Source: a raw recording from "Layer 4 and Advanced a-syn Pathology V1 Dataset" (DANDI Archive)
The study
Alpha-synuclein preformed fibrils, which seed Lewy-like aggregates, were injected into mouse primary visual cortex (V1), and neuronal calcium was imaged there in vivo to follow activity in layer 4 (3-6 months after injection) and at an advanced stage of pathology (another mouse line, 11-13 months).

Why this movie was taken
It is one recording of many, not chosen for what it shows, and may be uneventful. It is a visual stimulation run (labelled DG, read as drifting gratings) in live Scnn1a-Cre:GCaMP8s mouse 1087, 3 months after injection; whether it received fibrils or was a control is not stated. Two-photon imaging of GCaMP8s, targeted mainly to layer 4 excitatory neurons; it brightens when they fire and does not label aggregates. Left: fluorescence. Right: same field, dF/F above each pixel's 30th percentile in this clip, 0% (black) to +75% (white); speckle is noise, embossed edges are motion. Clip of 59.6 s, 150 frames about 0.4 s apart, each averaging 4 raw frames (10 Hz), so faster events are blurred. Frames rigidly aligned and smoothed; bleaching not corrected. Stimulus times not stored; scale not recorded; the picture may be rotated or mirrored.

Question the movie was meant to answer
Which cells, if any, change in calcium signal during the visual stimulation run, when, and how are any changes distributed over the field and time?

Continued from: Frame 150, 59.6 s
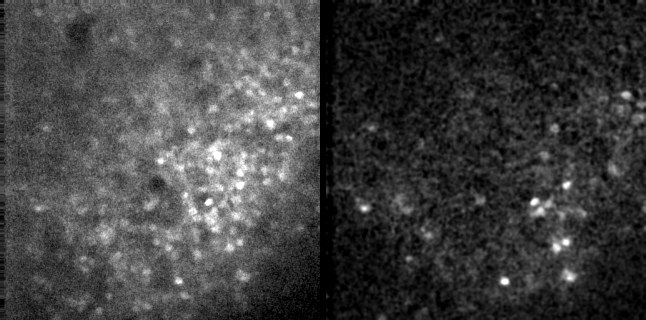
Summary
Layer 4 excitatory neurons receive thalamic visual input. When they spike, calcium enters and GCaMP8s brightens, then dims as calcium is cleared. Here, firing passed between small sets of neurons while most labelled cells stayed near baseline. About 10–14 cells stood out at a time in the first 6 s, usually fewer than eight from 24 to 58 s, and about 14 again in the last frame. Cells by the vessel and band led at 0–5 s, and a local group at the band's tip fired at 12–14 s. One in-band neuron, with a distant partner rising in step, then stayed strong from 13.6 s for over 5 s, too long for indicator decay alone, so it probably spiked repeatedly. Nine scattered cells switched on in one frame at 22.4 s, the broadest recruitment, and quieted by 27.6 s. Another scattered set followed at 28.8–30.4 s. From 33 s, firing favoured a group near the field's edge, which re-engaged from 40 s. A far-end neuron fired strongly at 51–53 s, and the outer margin took over from 56 s. Diffuse signal repeatedly fell and recovered by a similar fraction in cells, neuropil and vessel gaps. Brief blurs at 21.6 and 58.4 s and sideways jumps near 31.2 and 59.2–59.6 s cloud weak onsets there.

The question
The movie answers this partly. It shows clearly that individual neurons change: strong cells stand out at 0.0 s, two different sites at 14.4 s, a pair of in-band neurons at 23.2 s during a background collapse, and a new mixture at 59.6 s. Changes are sparse, scattered or in small local groups, and mostly staggered, with near-synchronous recruitment at 22.4 and 59.2–59.6 s; at 39.2 s only a few cells, mostly near the edge, remain raised. Several neurons return repeatedly. Responses lasting several seconds and surviving background drops are the firmest evidence. The movie cannot show which changes are grating responses, because stimulus times are absent, nor whether seeding matters, because treatment is unknown. dF/F also hides steady firing and decreases below baseline, and bleaching is uncorrected.

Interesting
1. The in-band neuron beside the small dark gap is active at about 2–10, 13–25, 29–33 and 59 s but quiet at 39.2 s. It could be repeatedly driven by a preferred grating, or be unusually excitable. I am fairly sure it is one cell, unsure of the cause. Align its trace to stimulus times, and compare blank-screen runs and control animals.

2. The close pair near the edge fires together (35–37 and 42–44 s), with the same member leading by about 1.6 s both times, yet separates at 45.6 s. This suggests partly shared input with individual tuning or thresholds. Confidence is moderate, since two episodes are few and neuropil can mix nearby signals. Test with neuropil-corrected noise correlations, tuning curves, and single-cell optogenetic stimulation.

3. Diffuse signal reached low points at 3.6 s intervals between 19.6 and 30.4 s, but irregularly elsewhere, with little overall periodicity at that interval. The drops scale with local brightness and most leave sharpness unchanged, so added screen light and focus are unlikely; changing excitation or collection, or calcium falling throughout the tissue with brain state, would fit. Fast whole-field fluctuations also occur in a spontaneous run from this mouse a month later, so they need no grating. Confidence in a neural cause is low. Test with laser-power, pupil and running records and a calcium-insensitive red marker.

